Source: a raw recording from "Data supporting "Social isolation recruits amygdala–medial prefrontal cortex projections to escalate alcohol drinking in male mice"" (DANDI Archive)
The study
The authors image neurons of the basolateral amygdala (BLA) or medial prefrontal cortex in male mice before or during social isolation, in a drinking task and a resident-intruder task. They ask how isolation and the BLA-prefrontal pathway affect alcohol drinking and neural responses to alcohol and social contact.

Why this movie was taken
It is one of many resident-intruder sessions, recorded before or after 14 days of isolation, with or without stimulation; it was not chosen for what it shows. Freely moving C57BL/6J male M1-3 was isolated for 14 days. One-photon miniscope imaging through a GRIN lens in prelimbic cortex; GCaMP7f brightens when a neuron is active. Chrimson-expressing BLA axon terminals there receive 20 Hz red light (590-650 nm). An unfamiliar juvenile entered the home cage roughly 50 s before the clip and stays throughout; the clip lies within the 5-min stimulation period. Contact times are not stored. Left: background-filtered fluorescence, fixed contrast. Right: rise above each pixel's 25th percentile in this clip (a difference, not dF/F). 200 frames, each averaging 3 raw frames, about 0.3 s apart, 0-59.7 s. No motion or bleaching correction was made; scale is not recorded; the picture may be rotated or mirrored.

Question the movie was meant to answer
What activity do prelimbic neurons show in an isolated mouse with a juvenile present during BLA terminal stimulation?

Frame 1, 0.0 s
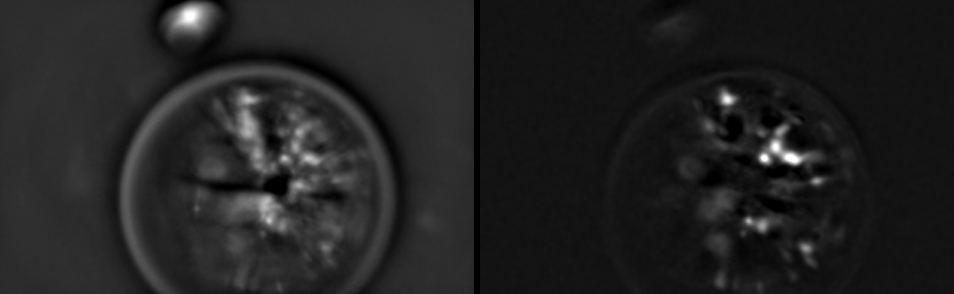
Prelimbic cortex neurons of a freely moving, isolated mouse are seen here through a GRIN lens. Excitatory pyramidal cells, local inhibitory interneurons and long-range inputs together set their firing. When a cell spikes, calcium enters and GCaMP7f brightens. The signal outlasts the spikes: it halves in about 0.3 s in visual cortex [PMC10060165], but takes several seconds in this study's other recordings, with or without stimulation, so a bright cell here fired recently and may already have stopped. BLA axons ending here are mainly glutamatergic; in slices, short 20 Hz trains excite prelimbic pyramidal cells directly and evoke feed-forward inhibition [PMC9803354], so driving these axons could raise some cells and quiet others. Here Chrimson-expressing terminals are already receiving 20 Hz red light and a juvenile has been in the cage for about 50 s, so the clip opens in an ongoing state and has no unstimulated baseline.

Activity is already sparse and uneven: a tight group of three or so compact, soma-like sources stands well above its own low level, with weaker ones near the lens edge and on the far side of the dark, probably vascular, branching gap. Broader, dim patches are probably deeper cells or neuropil out of focus. Some regions sit below their low level, which could be reduced activity, but tissue shift or background filtering could give the same look. One frame cannot assign this pattern to the light, the juvenile or spontaneous firing.

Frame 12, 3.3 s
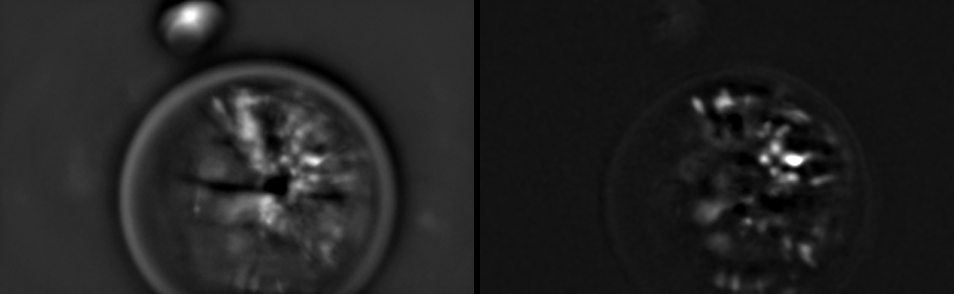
Neighbouring prelimbic neurons are now going separate ways rather than rising or falling together. In the tight group, one cell climbs by about 70% to a peak near 3.0 s. The rise view is saturated there and hides this, but the fluorescence view shows it. A climb this long means calcium is entering faster than it is cleared, so the cell has probably kept spiking for most of these 3 s. Its two companions do the opposite, losing a third to nearly half of their signal. Just beside them, two weaker sources climb to become distinct, and an elongated source near the lens edge brightens several-fold, while the small pair across the vascular gap fades.

The rises mark the cells firing now. The fades say less, because calcium signals in these recordings take seconds to decay even after firing stops. Steady 20 Hz input could produce such a mix if cells differ in BLA contacts and local inhibition, but ordinary spontaneous or social activity could too. The lens rim also shifts around 1.5–2.7 s, so tissue movement may contribute to the faint, streak-like changes; the climbing cell is the firmest evidence of activity.

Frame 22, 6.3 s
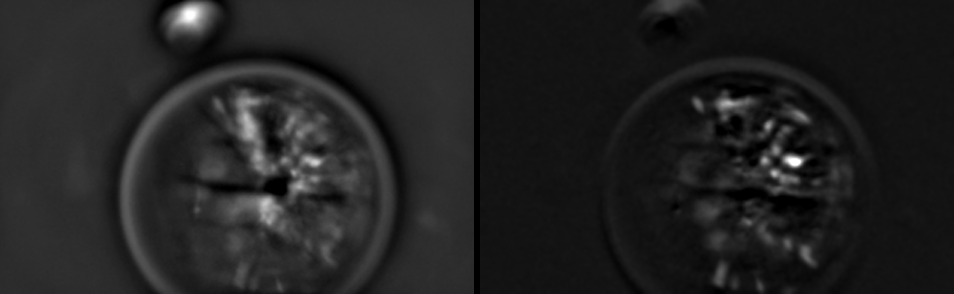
The leading prelimbic cell has passed its peak, and the firing has moved to smaller neighbours. Its signal falls by about a third between 3.3 and 6.3 s, although the saturated rise view makes it look steady. Firing has therefore slowed or stopped; the slow calcium decay typical of these recordings does not tell which. One of the weaker sources beside it peaks near 3.9 s and then drops, and its two nearest companions continue to dim. Meanwhile a small source on the other side of the group climbs until about 4.8 s and another, a little farther off, doubles by about 5.4 s, so these cells are still spiking. Peaks at different times in adjacent cells fit separate patterns of input better than a uniform drive from the BLA terminals, though they do not show which inputs are responsible.

The deepening dark band along the vascular gap is probably not silencing: it appears at 4.8 s, weakens at 5.4 s and returns with the lens rim, as displacement would produce. The faint new streaks beside the gap are equally doubtful as activity.

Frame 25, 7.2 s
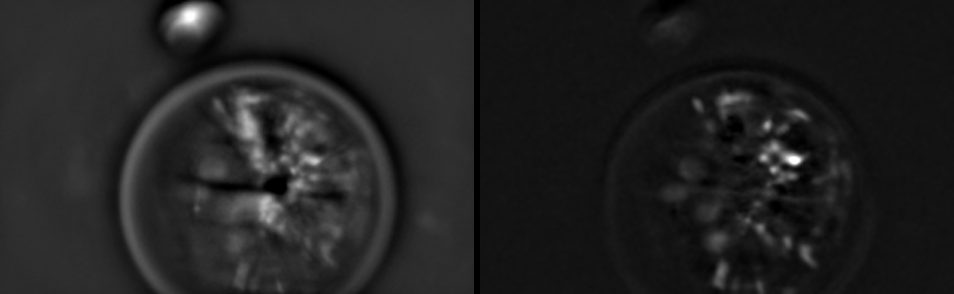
The leading prelimbic cell shows no new burst, while sources elsewhere begin to fire. A brief return of the tissue toward its usual position helps separate the two. By 6.9 s the lens rim and the dark band along the vascular gap have nearly vanished together, which supports reading the band as displacement rather than silenced neurons. As the tissue moves back, the leading cell and a companion regain a little signal, so part of their low at 6.3 s was displacement; the leading cell still sits about 30% below its peak.

Across the field, a broad, blurred source near the far end of the gap brightens steadily from 6.3 to 7.2 s, and an elongated source at the far lens edge does too. Both rise while the rim goes from bright through absent to dark, so calcium entry is likelier than movement; the broad one is probably a deeper cell.

A rounded, patch-like dark area near the upper lens edge also outlasts the movement. It could be a cell or neuropil quieter now than for most of the clip, though a vessel or filtering remains possible. Nothing here shows a field-wide response to the steady BLA drive.

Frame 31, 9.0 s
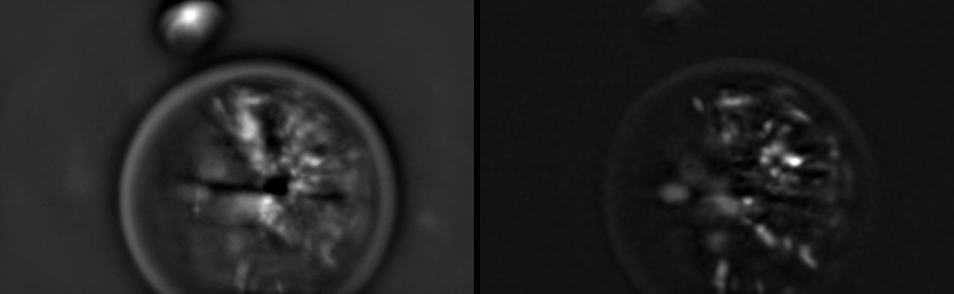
A second group of prelimbic sources is becoming active near the vascular gap while the original cell goes on fading. A broad, blurred patch beside the gap appears by 7.8 s and strengthens gradually, and a compact, soma-like spot at its edge follows from about 8.1 s, becoming distinct by 8.7 s. The source at the far end of the gap also keeps brightening. Much of this rise occurs at 7.8–8.7 s, when the lens rim is almost invisible, so calcium entry is likelier than movement. The broad patches are probably deeper cells or neuropil, though blood-flow changes beside a vessel could contribute. The original cell loses another sixth of its signal, a smooth decline that needs no further spiking to explain.

Such staggered onsets under unchanging 20 Hz input suggest that local circuit state or behaviour shapes when cells fire.

The dark patch near the upper lens edge fills over about 1 s, from 7.2 to 8.1 s, and stays filled at 9.0 s when the rim returns. A modest rise in activity there fits this better than displacement. The streaks at 9.0 s, by contrast, return with the rim and remain suspect.

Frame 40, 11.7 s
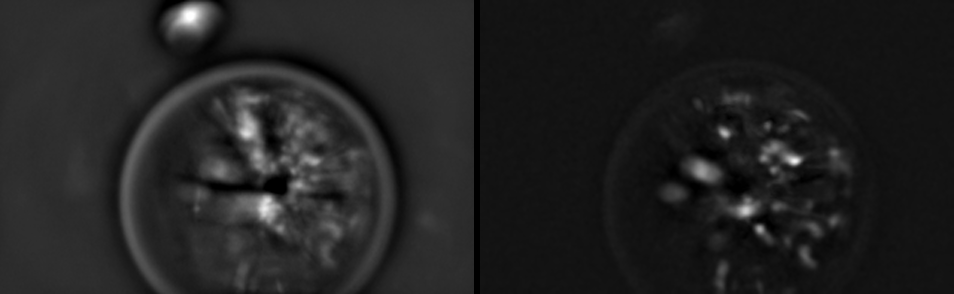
Prelimbic activity is spreading to new sources while the first cell continues its slow decline. Across the vascular gap from the second group, a large, smooth oval source emerges by 9.6–9.9 s and climbs steadily through 11.7 s, also becoming visible in the fluorescence view. GCaMP7f rises within a fraction of a second after a burst, so a ramp of more than two seconds suggests repeated spiking adding calcium, or several blurred cells joining in. It is probably out-of-focus somata or neuropil; a slow blood-volume change near the gap cannot be excluded.

Beside the gap, the broad patch gains a brighter core next to the earlier soma-like spot from 10.2 s, suggesting that a more local source now dominates. A compact source nearer the upper lens edge sharpens by 10.8 s and is still brightening at 11.4 s. Meanwhile, the original cell has fallen to about half its 3 s peak. Its fall is no faster now that other sources are rising, so nothing suggests they suppress it. This turnover under unchanged 20 Hz drive again argues against a uniform response, without identifying what recruits each cell.

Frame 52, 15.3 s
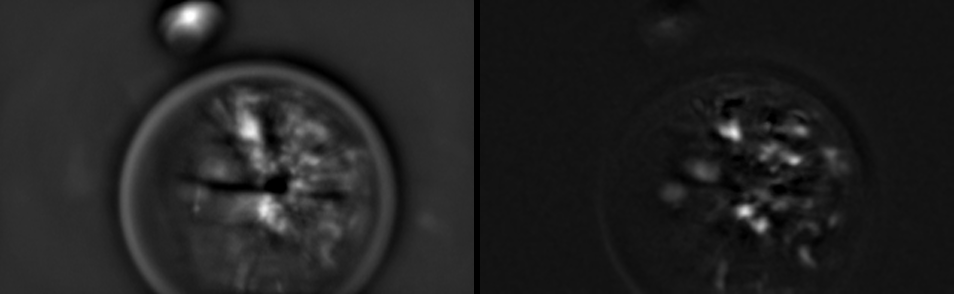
A prelimbic cell near the upper lens edge switches on as activity beside the vascular gap narrows to a compact source. The new cell is dim at 14.1 s and more than four times brighter by 15.3 s, when it is still climbing. Dark patches and a shifted rim appear at 14.7 s, but the climb is continuous across that brief shift, so recruitment is the better reading. An elongated source across the field near the lens edge rises over the same second.

Beside the gap, the earlier broad patch shrinks around its core, which brightens from 12.3 s, peaks at about 13.5–14.1 s and remains strong at 15.3 s. This fits one cell spiking repeatedly while blurred surrounding activity falls. A thin streak joining it to a nearby spot brightens within about a second, to 13.2 s, with the rim faint by 13.5 s. It could be a calcium-filled process, but the spot at its end brightens separately by 15.3 s, so neighbouring cells are at least as likely.

The oval halves in about 4 s. That is slow for GCaMP7f, but ordinary for sources in these recordings, so it shows that strong firing has ended, not when the last spikes came. The original cell is down to little over a third of its peak.

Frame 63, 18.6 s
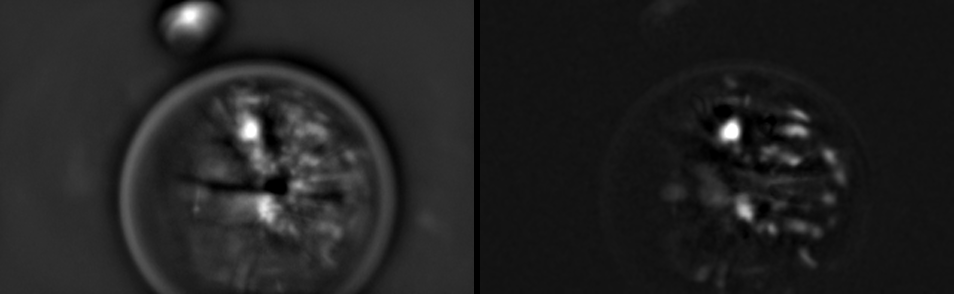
The prelimbic cell near the upper lens edge becomes the most strongly active in the field. Its core saturates both views from about 16.2 s, so its apparent plateau is a display limit; its unsaturated flanks keep brightening through 18.6 s. A climb of over 3 s with a stable, rounded, soma-like shape fits spiking that outpaces calcium clearance. The dark patch beside it may partly be the filter's shadow or tissue shift.

Other sources follow their own course. The oval across the vascular gap keeps fading. The compact source beside the gap weakens until about 17 s; then a second source, roughly one cell diameter away and nearer the gap, begins to rise, which gives the changed shape at 18.6 s. A small source beyond it rises within about a second to a peak near 17.4 s. Crescents toward the opposite lens edge brighten smoothly over 2–3 s, as active cells would. Their stretched shape is expected there, because GRIN lenses have strong off-axis astigmatism [PMC12048154]. The fine parallel streaks along the gap are less certain and may be movement. Strong recruitment again looks selective, but its trigger remains unknown.

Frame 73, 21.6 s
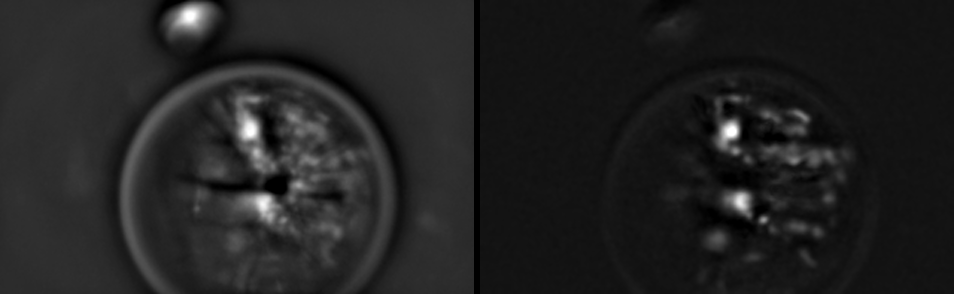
Prelimbic activity is shifting again. A second cell beside the vascular gap takes over from its neighbour, a new source switches on, and the strongly recruited cell near the upper lens edge passes its peak. The gap source brightens and broadens until about 20.7 s because the overlapping cell roughly triples its signal, while the earlier compact one fades. The two lie about a cell diameter apart, farther than the tissue shifts, so this is a second neuron rather than renewed firing in the first. The dark spot beside it may be the filter's shadow or displacement.

The new source is rounded and a little apart from the gap. It is absent at 19.5 s, faint at 20.1 s, and clear from 20.7 to 21.6 s, when the fluorescence view shows it too. Its isolated, blurred shape and ramp of about 1.5 s fit a slightly deeper neuron spiking repeatedly better than an edge displaced by movement. Two small spots between the upper cell and the gap also brighten by 20.7 s.

The upper cell peaks near 18.9 s and then dims by about a fifth. The streak beside it strengthens gradually from about 20.7 s, so it may be an adjacent cell rather than movement. The oval across the gap is nearly gone, so the steady 20 Hz drive still coincides with turnover among cells.

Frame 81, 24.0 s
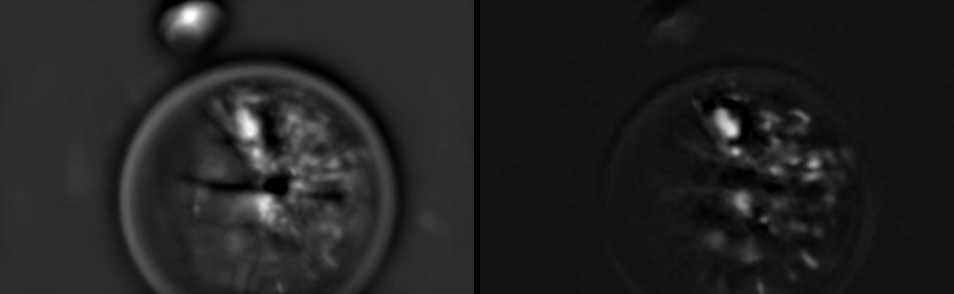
Several prelimbic sources begin to rise almost together, the clearest being one right against the strongly recruited cell near the upper lens edge. This companion is a dim extension at 21.6–22.5 s, strengthens through 23.1 s, when the lens rim is nearly invisible, and by 24.0 s almost matches the first cell, which keeps dimming. It fits an adjacent neuron, or another part of the same cell, accumulating calcium through repeated spiking.

Between about 22.2 and 23.1 s, at least seven other sources start to climb, from an elongated one at the upper lens edge to small cells near the gap and one at the far edge, while a compact cell to the side continues a rise already under way. A shift in behaviour or a shared input could align such onsets. The tissue jumped at 21.9 s, so the mouse may have moved just before; the rises continue after the rim settles, so displacement alone does not explain them.

The gap source loses over 40% of its signal in 2.4 s, as calcium clears after its burst. The deeper rounded source also fades, as a blurred neighbour emerges. The parallel streaks across the gap fade with the rim and return at a different slant, so they are probably displacement.

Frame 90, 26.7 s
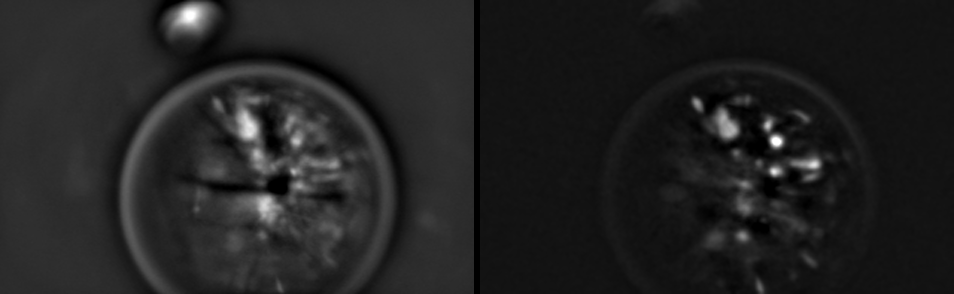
A prelimbic neuron is being strongly recruited across the dark flank from the upper lens-edge pair, while that pair fades. Its compact, round, soma-like source is weak at 24.0 s, distinct by 24.6 s and intense from 25.8 s. The rise view saturates, but the fluorescence view shows it still climbing to 26.7 s. It holds its place and shape, so repeated spiking that outpaces calcium clearance is likelier than displacement. A smaller source between it and the vascular gap doubles in parallel, and an elongated one at the upper lens edge rises too; shared input is possible, though overlapping rises cannot establish it.

The lens-edge pair and the gap source dim gradually, as expected once strong firing ends. A source farther to the side stretches into a bar by 26.4 s. Its inner part brightens smoothly from about 25 s without following the lens rim, so a second active cell lying against the first is a better explanation than movement. The streaks near the gap remain doubtful. Beyond the gap, a compact spot appears within about 0.6 s by 26.7 s; the rim also strengthens, but a shift this small is unlikely to light up an isolated spot, so it is probably a brief burst. Activity has again passed to different cells under constant 20 Hz drive.

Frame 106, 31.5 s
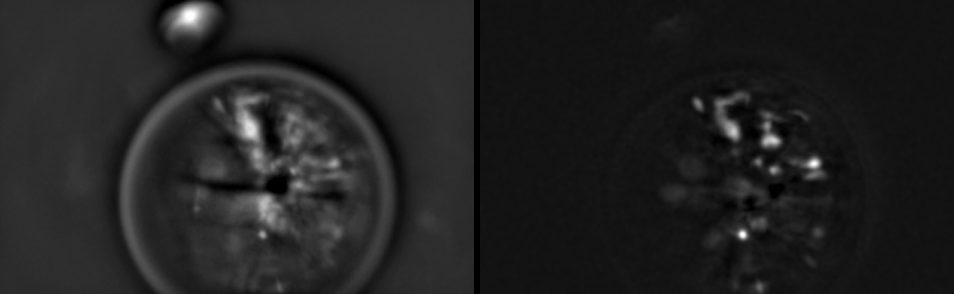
A prelimbic cell beyond the vascular gap switches on quickly while the strongly recruited cell across the dark flank declines. Its compact source gave a smaller burst at 26.7 s that had half faded by 28.8 s; it then more than triples between 29.1 and 30.3 s and peaks near 30.9 s, evident in the fluorescence view too. It holds its place as the rim strengthens at 30.6 s and fades by 31.5 s, so a rapid burst followed by a little further spiking is likelier than movement.

The earlier cell starts to fall as soon as it peaks at 26.7 s, though display saturation hides this until about 28.8 s; it has halved by 31.5 s. A neighbour emerges against it from about 28.5 s, giving two lobes of similar brightness. A small source nearby also rises at 28.2–29.1 s. The inner part of the side bar fades, while its compact outer end brightens again to about 30.9 s, so these are probably two cells.

The lens-edge pair keeps fading until 30.0 s, then its lower member nearly doubles by 31.5 s, forming a hook. The rise starts near a displacement but outlasts it, so renewed firing is likely. Under unchanged 20 Hz drive, cells still rise and fall at different rates.

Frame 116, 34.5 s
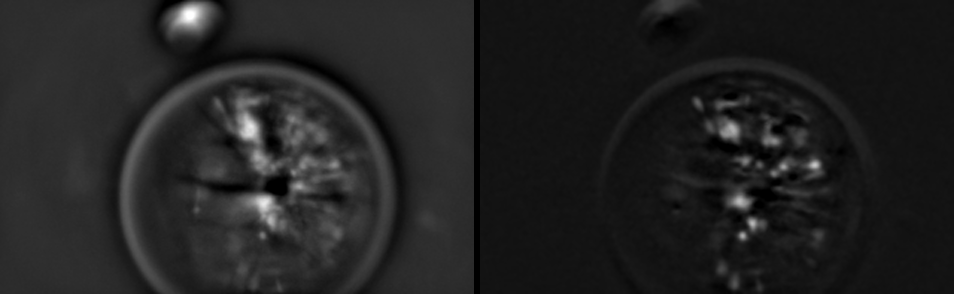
Activity beyond the vascular gap is passing from the cell that switched on near 30 s to its neighbours. That compact cell dims steadily, losing nearly half its signal in 3 s, which is a usual rate of decay for sources here, so its burst is probably over. Between it and the gap, a broad, rounded source emerges at 32.4 s, is clear by 33.0 s and climbs to about 34.2 s, also brightening the fluorescence view. Much of its ramp occurs while the lens rim is faint, so calcium entry into a deeper neuron or several blurred cells is likelier than movement. A smaller adjacent source peaks near 32.4 s, and a bright lobe beside it rises to a peak near 33.9 s, probably a second cell.

The lens-edge hook now looks like two structures: its lower end fills into a rounded, soma-like source by 33.0–33.6 s as the upper arm fades, supporting renewed firing there. The two-lobed source loses about a third of its signal. The streaks and dark flanks at 33.9–34.5 s return with the rim and probably reflect displacement. Neighbours again peak at different times under constant 20 Hz drive.

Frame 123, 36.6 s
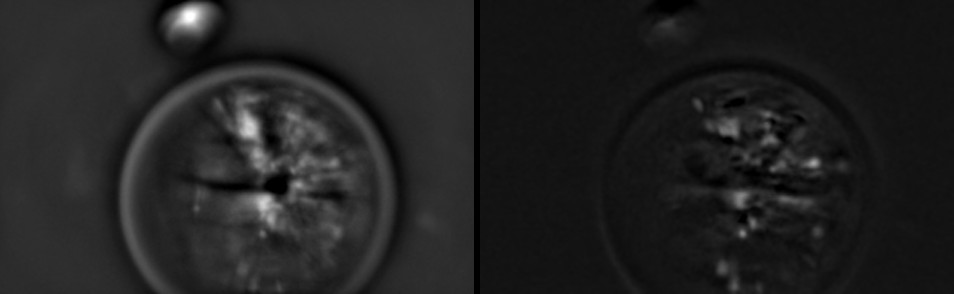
Prelimbic recruitment pauses in most of the field, so the sources lit in the last few seconds fade together. Between 34.5 and 36.3 s the broad source beyond the vascular gap loses about a third of its signal, the two-lobed source and the soma-like end of the hook lose nearly 30%, and the compact side cell less than a fifth. These are ordinary rates of calcium decay for cells in these recordings. The shared fading therefore needs only an absence of new bursts; it is not evidence of a common rise in inhibition. A hazy patch beside the hook also weakens.

Two elongated sources at the far lens edge are exceptions: they go on brightening until about 35.1–35.4 s and then hold, so new firing has not stopped everywhere, and the constant 20 Hz drive has not silenced the field. The lens rim fades over the same period, so a slow shift may add to the smaller changes.

The abrupt change at 36.6 s is displacement: within 0.3 s the rim turns dark, streaks cross the gap and the broad source breaks into an irregular shape. The side cell remains recognisable and has barely changed.

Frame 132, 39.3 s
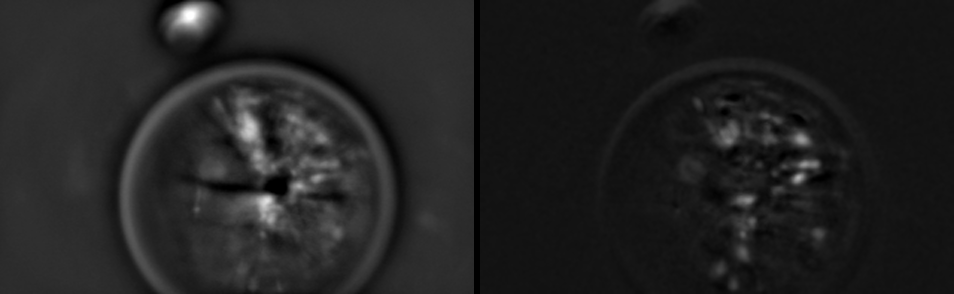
Several prelimbic cells are recruited within about two seconds of each other, ending the lull. The strongest early rise is the inner part of the side bar, which more than doubles to a peak near 38.4 s, mostly with the lens rim faint or changing sign, so it is probably a cell beside the compact outer one. A rounded source between the side cell and the upper lens edge ramps from 37.2 s and is still climbing at 39.3 s, and a compact source beside the side cell becomes clear by 38.4 s. Ramps this smooth favour repeated spiking that accumulates calcium over displacement.

Beyond the vascular gap, the broad source fades until 38.4 s, then a narrower one brightens modestly at its place within about 0.6 s, perhaps a sharper, shallower cell bursting. Another source farther from the gap follows from 39.0 s, as the two small cells between them weaken. Overlapping onsets could reflect shared input or a change in behaviour, but so few can also coincide by chance, and the constant 20 Hz drive does not explain their timing.

The pale ring at 39.3 s appears as the rim returns and remains doubtful.

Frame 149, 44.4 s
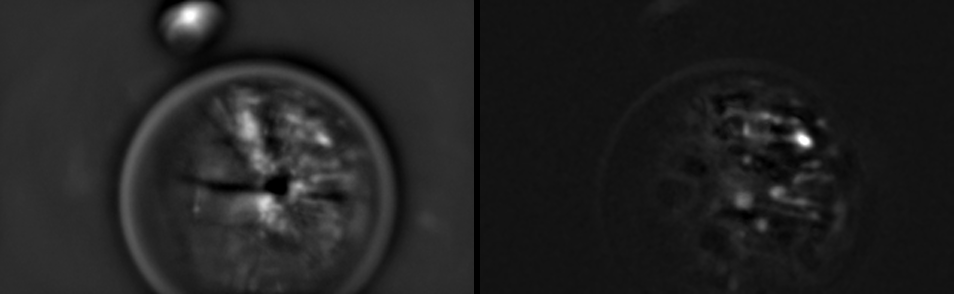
A prelimbic cell that began ramping before 39 s is now the most strongly recruited in the field, while several others fade. The source between the side cell and the upper lens edge brightens through 41.1 s and saturates the rise view from about 42.0 s. The fluorescence view shows it climbing on to about 44.1 s, more than doubling over the interval. Its stable position and a ramp of over 7 s favour sustained spiking over displacement. The dark crescent beside it may be the filter's shadow.

Beyond the vascular gap, the narrow source fades by 41.1 s, then a rounder one rises there by 42.0–42.6 s, so the same cell may have fired again or an overlapping one taken over. A compact neighbour appears between 40.2 and 41.1 s, peaks within another second, then halves in under 3 s, a burst followed by calcium clearance. The side pair and the broad source nearer the upper lens edge also decline.

Near the gap, a small, soma-like source rises steadily from 42.3 s and is distinct by 43.5 s, so it is probably an active cell. Its trailing streak could be a process or adjoining cells, but displacement is also possible because parallel streaks accompany it. Recruitment remains selective under constant 20 Hz drive.

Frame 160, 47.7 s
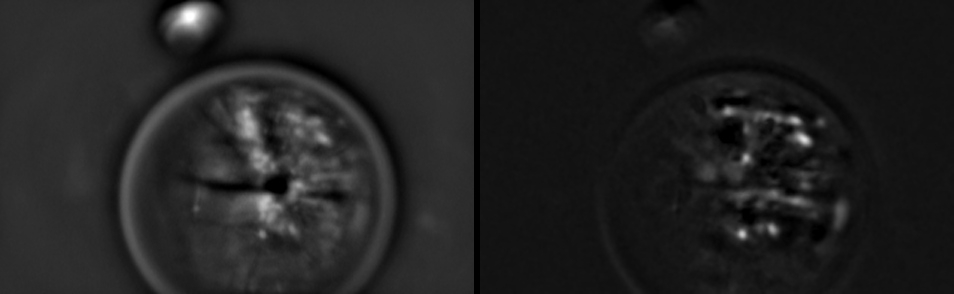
Prelimbic activity is passing to new compact cells on both sides of the vascular gap as the most strongly recruited cell fades. On that cell's side, a small soma-like source beside the gap is faint at 44.4 s, climbs to a clear peak by 46.2–46.5 s and largely holds, and another compact source near the lens edge more than doubles steadily. Beyond the gap, the rounded source fades while a compact group farther out appears: one member from about 46.2–46.5 s, a second from about 47 s. Both brighten quickly through 47.7 s, when the fluorescence view shows them too, and their steep, localized climbs favour repeated spiking over displacement. The strongest cell has been declining from its peak at about 44.1–44.4 s and has lost a third of its signal by 47.7 s; saturation makes it look steady for longer.

The streaks beside the gap persist while the rim is faint, so processes or adjoining cells are possible. Their merging into bars at 47.7 s, with a darkened rim, is probably movement. Two hazy patches near the gap are less clear: they brighten over about four frames from 46.8 s, while the rim is changing, so deeper activity and displacement both remain possible. Steady 20 Hz drive again does not set the timing by itself.

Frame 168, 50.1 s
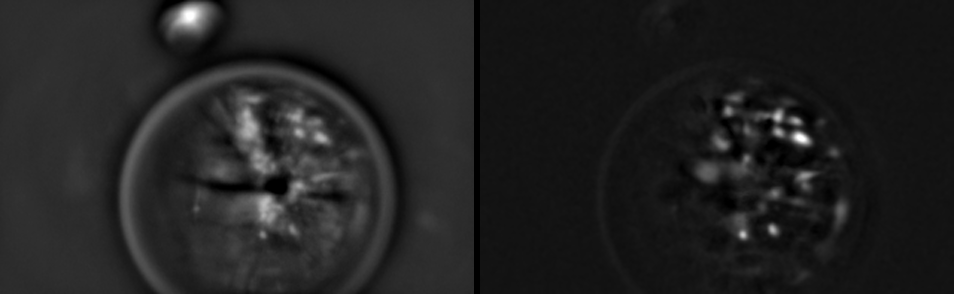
Several prelimbic sources are strengthening together between the vascular gap and the upper lens edge, while the newest group beyond the gap starts to fade. The largest rise is in a compact cell beside the brightest one: it is barely visible at 47.7 s and about six times brighter by 50.1 s. A bar-like neighbour toward the lens edge strengthens too, and a wedge-shaped source beside the gap more than doubles. The brightest soma-like cell interrupts its decline and gains about a tenth. The lens rim stays faint through most of this, so spiking and calcium build-up are likelier than movement; shared input is possible but unproven. Not every member joins in, since a compact cell nearer the edge levels off by 49.2 s and then dips.

One hazy patch near the gap grows to about 49.2 s and persists after the rim fades, so it is probably a deeper active cell. Its companion fades, as does the bar along the gap, which fits displacement. A curved source brightens smoothly from about 48.3 s where a dark patch was filling, so it is probably recruited as well.

Beyond the gap, the two compact cells peak near 48.3 and 48.9 s, then decline gradually, as calcium clears after their bursts under unchanged 20 Hz drive.

